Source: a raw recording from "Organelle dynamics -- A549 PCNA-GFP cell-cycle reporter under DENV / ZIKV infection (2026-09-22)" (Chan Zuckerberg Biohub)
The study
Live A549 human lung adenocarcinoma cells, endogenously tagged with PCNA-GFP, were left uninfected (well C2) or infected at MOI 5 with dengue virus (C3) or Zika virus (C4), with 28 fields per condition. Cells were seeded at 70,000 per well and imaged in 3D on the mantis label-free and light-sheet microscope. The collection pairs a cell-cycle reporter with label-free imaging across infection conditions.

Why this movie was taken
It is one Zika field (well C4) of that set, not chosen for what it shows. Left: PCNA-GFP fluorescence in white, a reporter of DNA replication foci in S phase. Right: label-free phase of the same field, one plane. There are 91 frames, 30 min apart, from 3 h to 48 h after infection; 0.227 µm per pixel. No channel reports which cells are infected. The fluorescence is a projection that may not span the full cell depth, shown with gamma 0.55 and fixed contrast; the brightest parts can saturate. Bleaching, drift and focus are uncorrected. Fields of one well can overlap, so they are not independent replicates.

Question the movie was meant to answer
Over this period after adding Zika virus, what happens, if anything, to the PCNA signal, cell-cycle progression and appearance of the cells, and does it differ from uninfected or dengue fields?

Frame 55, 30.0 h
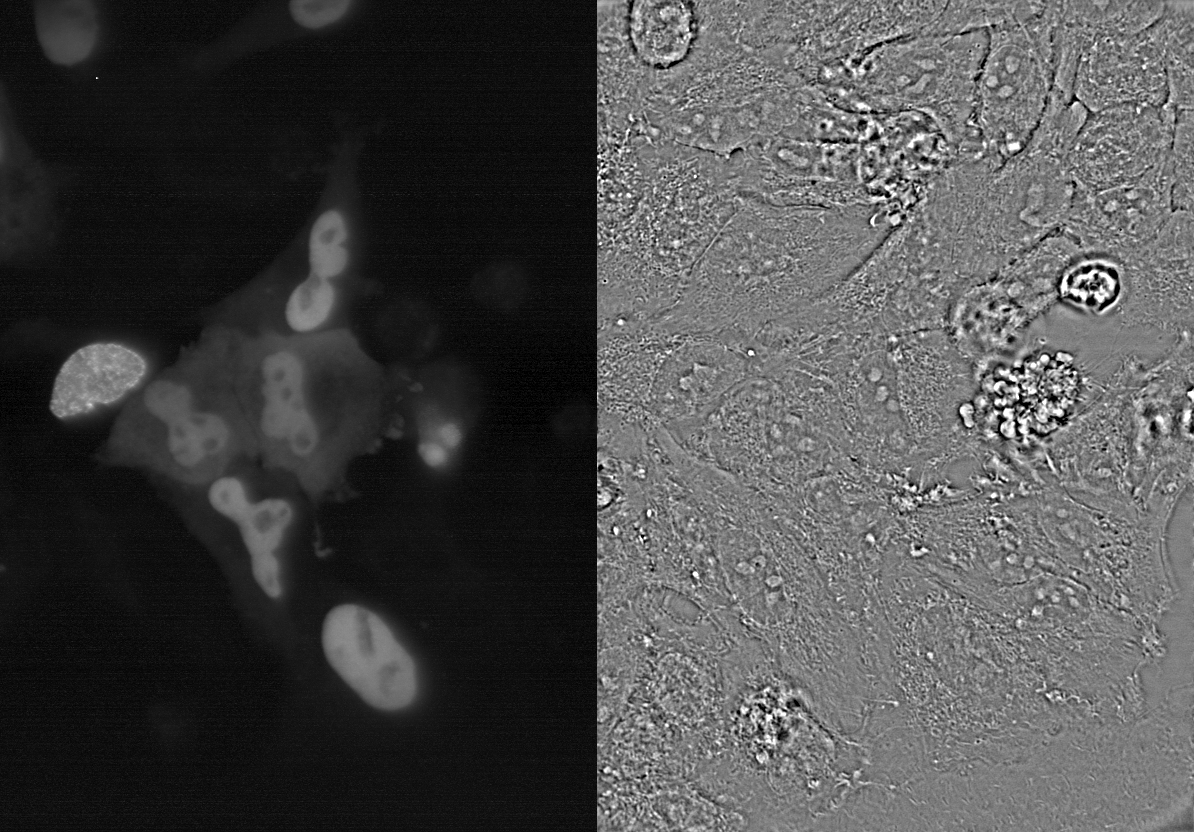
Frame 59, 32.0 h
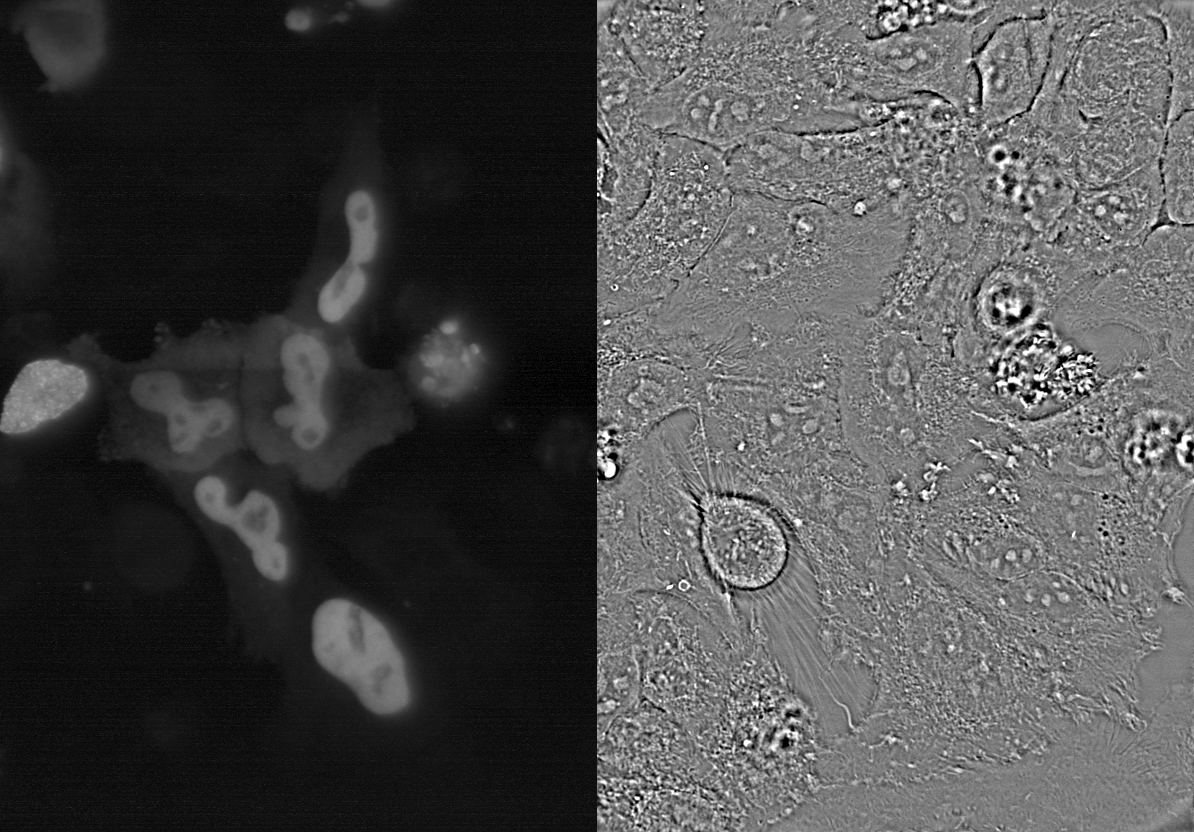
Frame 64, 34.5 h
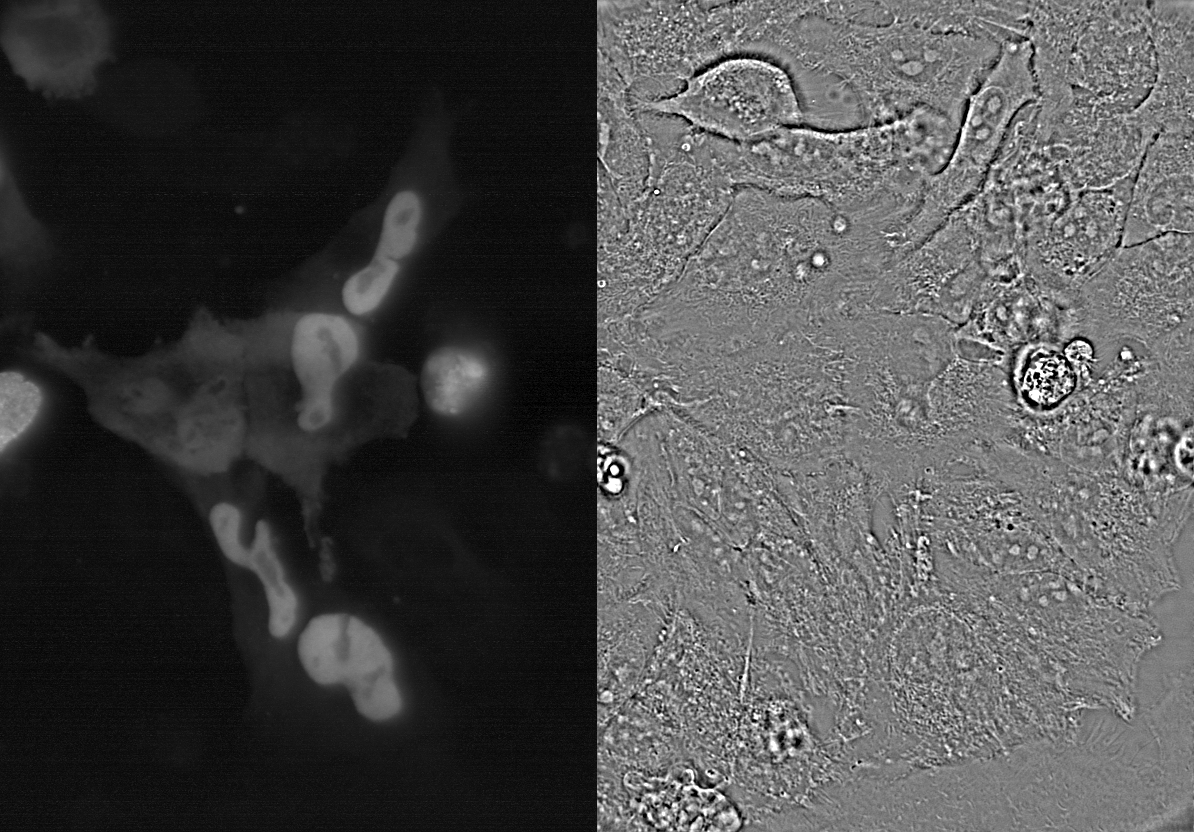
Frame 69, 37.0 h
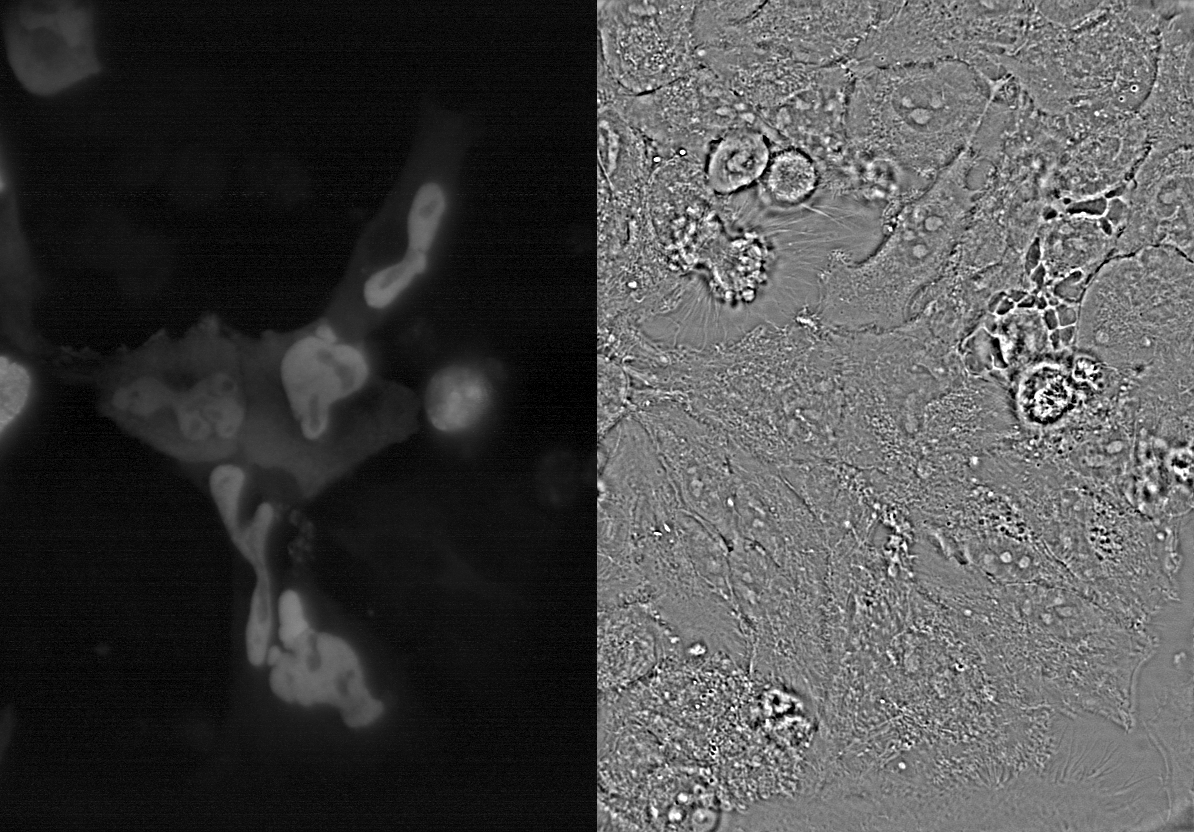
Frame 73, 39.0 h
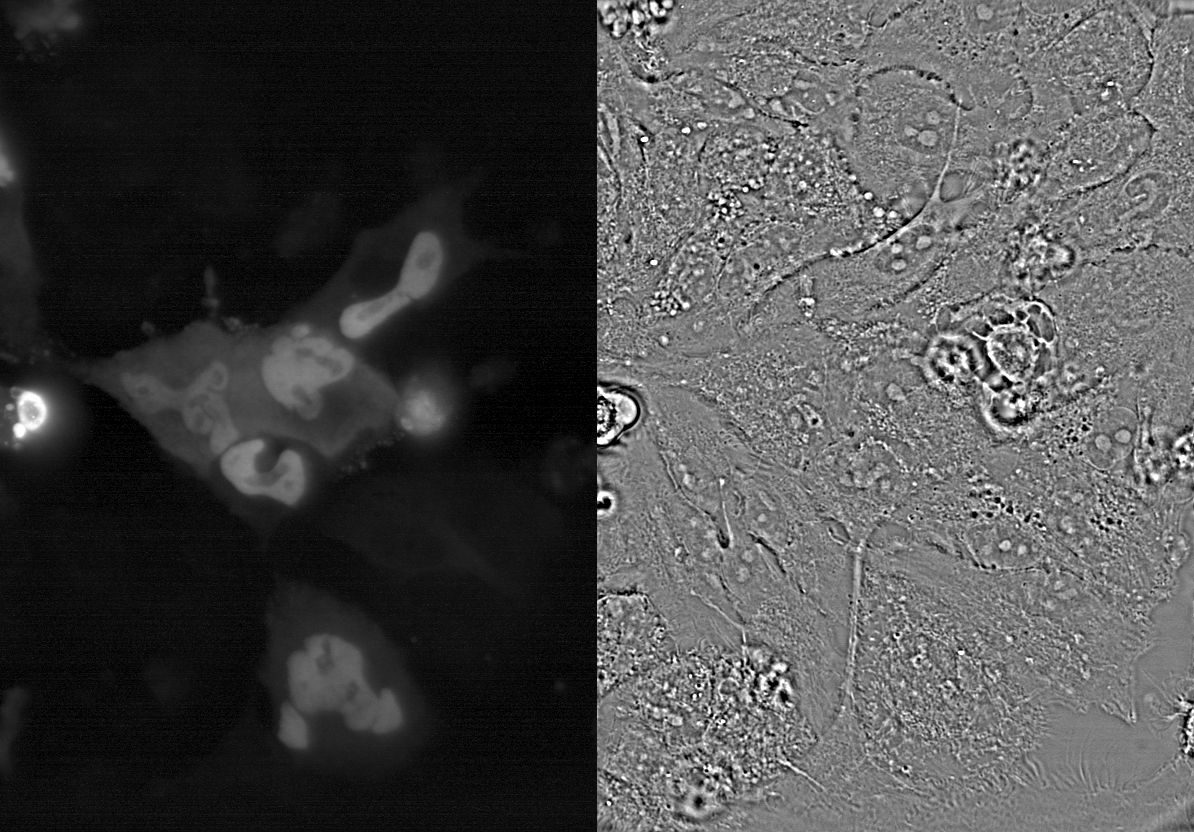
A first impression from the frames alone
One sister nucleus loses PCNA while its sister nucleus swells and brightens. At 32.5 h both lobed nuclei hold PCNA weakly over their cytoplasm. By 33.5 to 34.5 h one has faded nearly to cytoplasmic level, while its sister's upper lobe rounds, enlarges and becomes much brighter. The notes treat this as a rupture in one cell; the near-simultaneous gain in the other is not explained. If the sisters still share a cytoplasmic bridge or have begun to fuse, PCNA released by one nucleus could be imported by the other, so the intact nucleus acts as a sink. Alternatives are two independent events (rupture, plus late recovery of import) or a change in nuclear height under the projection. A dark line between the cells is still visible, so sharing is a guess.

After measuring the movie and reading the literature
Sister nucleus brightens without clearly draining its leaking twin
In one pair of sister cells in a Zika-exposed culture, one nucleus spilled its PCNA into its own cell just as its twin swelled and brightened, but the leaking cell's measured total did not fall enough to account for the twin's gain.

The tests that would decide this could not be run: no 3D stack, membrane or midbody marker, independent nuclear marker or photobleaching is available. The finding rests on one pair of sister cells, and 0 of 5 other movies showed a paired loss and gain, sampled by eye every sixth frame.

What is seen is clear. The sisters divide at about 25.5-26 h. Between 33.0 and 33.5 h the left nucleus loses most of its PCNA contrast (brightest 5% from 0.130 to 0.084). From then to 36 h the right nucleus rounds and brightens, and by 35.5 h its integrated signal has risen from 703 to 1185. A neighbouring nucleus goes 850 to 812 over that period, so the whole field did not brighten.

If the left nucleus supplied the whole gain, its cell should lose about 62% of its total. It goes 781, 767, 769 and then 865, and the higher threshold agrees. That argues against full supply. It does not exclude a smaller exchange. Totals scattered by up to about 27% between frames in an earlier, more crudely masked window, and the left total had already drifted from 992 to 781 before the leak. The seam persisted but weakened (0.64 to 0.33). Cytoplasm rose on both sides in two of three bands, but the third and the median strip went the other way.

The projection could have shaped the amounts. Its type is not stated and it may not span the cell, so a projected total is not mass: spreading PCNA into thin cytoplasm could hide a loss, and a rounding nucleus could gain apparent signal. The 26% rise of the pair sum is within the scatter. The projection is less likely to have produced the qualitative fade of one nucleus, which stays in view.

Envelope rupture on the left is inferred. The nearest paper opened, PMC4962089, describes ruptures with recovery, and nuclear blebs rupture after mitosis in PMC13761373. Recovery here is weak: the outline returns by eye, but brightest-5% over median rises only from 2.3 to 2.5. The right nucleus's gain is unexplained; import from its own cytoplasm fits only the first hour, since the cytoplasmic integral recovers by f65.

Later the right nucleus falls in turn, more than the field dims, and by eye the boundary vanishes by about f77-91; fusion and overlap were not separated. Look-alikes in Zika 0034 and dengue 0131 show replication foci in the brightening nucleus. Nothing here ties the event to Zika. What is left as new is a coincidence in one sister pair.

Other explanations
Percentages overlap and are judgements.
1. PCNA from the left nucleus feeds the right through a bridge or early fusion (about 12%). For: coincident onset; seam weakens during the event, to 0.16 in one band at f65; in rows 440-465 cytoplasm rises on both sides together from f61 to f63 (left 0.043 to 0.073, right 0.035 to 0.059), and in rows 345-365 on both sides by f62; seam gone later by eye. Against: left projected total does not fall by anything near the right gain at either threshold; the median strip right of the seam falls over f61-63, 0.033 to 0.027; in rows 368-385 the left/right ratio goes 0.74 to 1.50 by f64, so the sides do not equalise. These bands are fixed image rows crossed by a dark horizontal band, while the cells move, so they do not decide.
2. Projection, height or local focus in the right nucleus (about 20%). For: nucleus rounds; total rises more than its cytoplasm supplies. Against: neighbour steady; edge sharpness 0.163 to 0.156. Not testable without the stack.
3. A common mechanical trigger on both nuclei (about 10%). For: both deform for hours. No force readout.
4. S-phase entry of the right nucleus (about 3%): no replication foci seen by eye at f60-76.

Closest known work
Nearest opened: PMC4962089 (passages read), spontaneous nuclear ruptures in lamin A/C-deficient cells, with loss and recovery of a nuclear reporter, mean half-time 54 ± 44 min, in fast and slow populations. Same: abrupt loss of nuclear signal. Differs: lamin-deficient cells, NLS reporter with an H2B reference, clearer recovery. Left as new: only the near-simultaneous opposite change in two sisters, n = 1, cause unknown.
PMC13761373 (passages read): nuclear blebs form mostly within 12 h of mitosis, then rupture repeatedly. Same: misshapen nucleus loses signal about 7.5-8 h after division. Differs: mouse fibroblasts, small blebs.
PMC10754076 (passages read): Zika replication compartments converge beside the nucleus; the passages read report no rupture.
PMC13288479 (abstract opening only): Zika clusters vesicles on one side of the nucleus in A549; no leakage mentioned there.
PMC6071280 (abstract opening only): Zika E or prME fuses insect cells; bears only on the later seam loss.
Searches on sister exchange and competing nuclei returned no matching mammalian result in the titles and openings.

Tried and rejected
First segmentation let the boundary wander and included neighbouring nuclei; replaced by a constrained seam. The f56 strip and seam values in a check are also unreliable, as the seam lies near the right nucleus. Strip values left of the seam include nucleus and are not used as cytoplasm. Cross-seam bands point both ways and are reported as undecided. The division as mass-balance calibration: mother nucleus 1776 at f45 and pair 1811 at f47 agree, but f46 failed and later frames range 1392-2163, so the f47 match alone proves nothing; it only sets an error. Bottom-nucleus integrals from f65 and late nuclear integrals include merged objects and are not used. The a check cytoplasm rise at f70 may include overlap with the lower cell. Late merging of cytoplasms was seen by eye only, not tested against overlap.

